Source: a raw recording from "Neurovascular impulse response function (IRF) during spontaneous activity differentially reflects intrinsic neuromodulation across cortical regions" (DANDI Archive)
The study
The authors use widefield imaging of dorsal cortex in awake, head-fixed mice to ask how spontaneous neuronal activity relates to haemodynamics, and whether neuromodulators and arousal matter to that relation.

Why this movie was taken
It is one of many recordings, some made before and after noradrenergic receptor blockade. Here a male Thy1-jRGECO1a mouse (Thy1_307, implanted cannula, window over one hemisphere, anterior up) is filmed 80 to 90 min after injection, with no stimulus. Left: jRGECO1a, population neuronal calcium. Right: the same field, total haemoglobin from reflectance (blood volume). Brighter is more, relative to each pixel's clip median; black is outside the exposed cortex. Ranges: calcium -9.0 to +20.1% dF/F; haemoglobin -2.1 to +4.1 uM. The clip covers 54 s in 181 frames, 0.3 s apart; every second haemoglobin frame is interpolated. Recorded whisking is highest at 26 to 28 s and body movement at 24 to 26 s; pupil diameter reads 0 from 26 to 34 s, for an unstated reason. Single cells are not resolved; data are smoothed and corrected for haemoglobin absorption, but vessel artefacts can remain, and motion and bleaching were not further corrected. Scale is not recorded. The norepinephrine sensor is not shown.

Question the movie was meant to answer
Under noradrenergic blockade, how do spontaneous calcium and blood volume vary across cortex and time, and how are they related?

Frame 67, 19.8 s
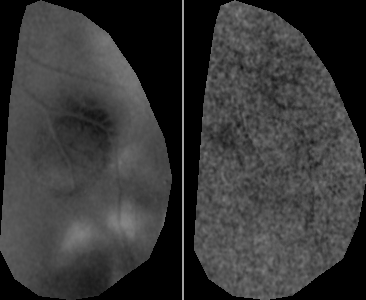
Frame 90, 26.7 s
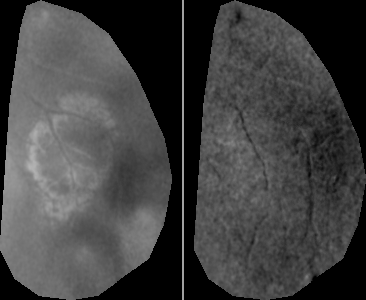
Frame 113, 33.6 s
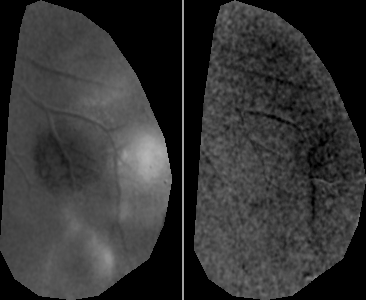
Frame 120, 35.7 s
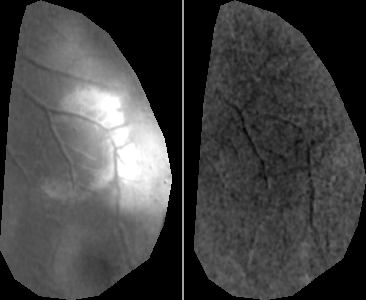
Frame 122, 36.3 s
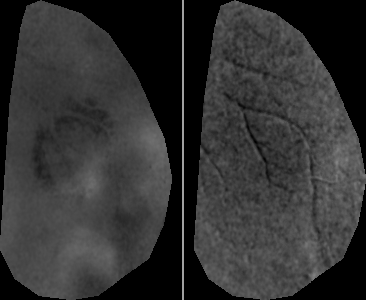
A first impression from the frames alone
Lateral cortex is quiet and then loses blood around the clip's main whisking and movement bout. Recorded whisking is highest at 26 to 28 s, yet lateral calcium is low at 26.1 to 27.6 s while the medial rim and interior are strongly active. Lateral haemoglobin, already falling, continues to its low near 31 s. In untreated awake mice, whisking and movement usually raise activity in whisker cortex and are followed by blood volume increases. Loss of noradrenergic drive could weaken or reverse this regional arousal response. It is one bout, its absolute size is unknown, and the identity of lateral cortex is not confirmed.

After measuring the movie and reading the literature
Side cortex stays quiet as a mouse whisks
When a drug-treated mouse with very small pupils whisked, the side of its cortex was quieter than the middle and lost blood, but the quiet began before peak whisking, blood also dipped without whisking, and similar quietening is published for untreated running mice.

Untestable first: there is no vehicle recording, one baseline movie, no onset-resolved whisking, no whisker map and no sleep recording. The noradrenergic cause therefore cannot be judged.

The event is seen. At the whisking peak (26-28 s) lateral calcium is -1.7% while medial rim and interior are +8.1 and +5.1. Lateral haemoglobin falls from +0.55 uM at 22.5 s to -1.83 near 31 s. The fall includes anterior cortex and spares medial cortex.

Its tie to peak whisking is loose. Lateral calcium dropped by 22.2 s, and more than half of the blood fall came before 26.1 s. Weaker whisking was already present, so order is unresolved. Dips also occur without whisking: 1.8 uM here at 16.5 s, and 2.2 and 2.2 uM in the same mouse's other blockade movie. This event is the largest in its clip.

The strongest claim kept is relative: with whisking, lateral cortex is lower than medial in 5 of 5 calcium movies, 3 mice, baseline included. A study of untreated mice reports the same signs with running (PMC5883328), so blockade is not needed for such a gradient. Others report awake whisking raising vibrissa-cortex activity and blood volume (PMC7758068).

An absolute contrast remains. Lateral calcium falls with whisking in 4 of 4 blockade movies (p 0.007; 3 of 3 without this one, p 0.014) and rises in 1 of 1 baseline. No single blockade movie is significant, this movie's effect vanishes without the event (r -0.11), and arousal differs (pupil 54 vs 6). It is a lead.

Blood volume is only partly explained. A response function from the same mouse's other blockade movie predicts 1.2-1.6 of 1.6-2.1 uM lost in 4 of 4 lateral placements. It fails in 3 of 3 anterior regions, has cross-validated R2 of 0.10-0.13, and functions from other mice or baseline do not transfer. Arousal from drowsiness, known to lower blood volume, is a candidate for the rest, but sleep is inferred from pupil alone. Blood loss after whisking does not repeat consistently: lag 4 s r is -0.58 here but -0.23, +0.14, +0.38 in the other blockade movies and -0.12 at baseline. It does occur in an untreated mouse (r -0.78 at 2 s), so blockade is not required for it.

Averaging and excerpting do not create the contrast, but one bout in a 54 s excerpt can overstate its meaning. I call it a new case of a known kind.

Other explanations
1. Arousal from drowsiness or NREM with awakening-related blood loss; the main candidate for the unexplained anterior part (about 40% as contributor). For: pupil near 6%, flatter lateral calcium during whisking, broad fall; published falls on waking. Against: no EEG/EMG; pupil 0 may be lost tracking or eye closure; haemoglobin recovers within about 6 s of its low; medial cortex did not fall. 2. Blockade turns whisking from activating to suppressing lateral cortex (about 15%). For: absolute sign negative in 4 of 4 blockade movies (p 0.007) and positive in the one baseline. Against: one baseline from one mouse, no vehicle, pupil 54 vs 6, no single blockade movie significant, related suppression published without blockade. 3. Chance overlap of a spontaneous low with one bout (about 30% for this event). For: 25th percentile only, low begins by 22.2 s, similar lows and dips without whisking. Against: gradient repeats in 5 of 5. 4. Motion or haemoglobin-correction artefact (about 5%). Against: broad, not vessel-shaped; lateral calcium-haemoglobin correlation is about 0 at zero lag (0.03) and peaks at 2-4 s (0.57, 0.73). Motion was not successfully measured.

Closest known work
PMC5883328 (opened), nearest: widefield voltage imaging, untreated mice; barrel cortex hyperpolarises and limb cortex depolarises with running. Same spatial signs; differs in indicator, running versus whisking, no blockade. It notes that whisking studies in stationary mice found depolarised or unchanged potential. PMC7758068 (opened): awake whisking raises vibrissa-cortex activity and blood volume, the opposite of this event; NREM-to-wake transitions lower blood volume. PMC10352318 (opened): waking lowers cortical blood volume, mainly juveniles with an adult reanalysis. PMC11209646 (opened): arousal relates differently to voltage and haemodynamics by area. PMC13183868 (opened): micro-arousals under 5 s lower motor-cortex firing. None that I opened combines whisking with adrenergic blockade; that sign contrast is what is left as possibly new.

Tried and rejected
Motion: phase correlation gave shifts of tens of pixels on noisy frames and was discarded; the vessel-relief index did not settle it. Response functions from other mice and baseline did not transfer; anterior regions were not predicted. Apparent sensitivity to ridge strength (lateral r 0.83 to 0.28) came from penalising the intercept and vanished when it was left free. My first-pass idea that ordinary coupling explains the whole blood fall was dropped. Not run because data are absent: vehicle, onset-aligned averages (only 2 s bins), whisker-cortex mapping, EEG/EMG, norepinephrine signal. Display: each pixel's clip median is removed, so absolute level is unknown; 54 s excerpts and 8-bit scaling cannot create the medial-lateral contrast but a one-bout excerpt can overstate the link to whisking.

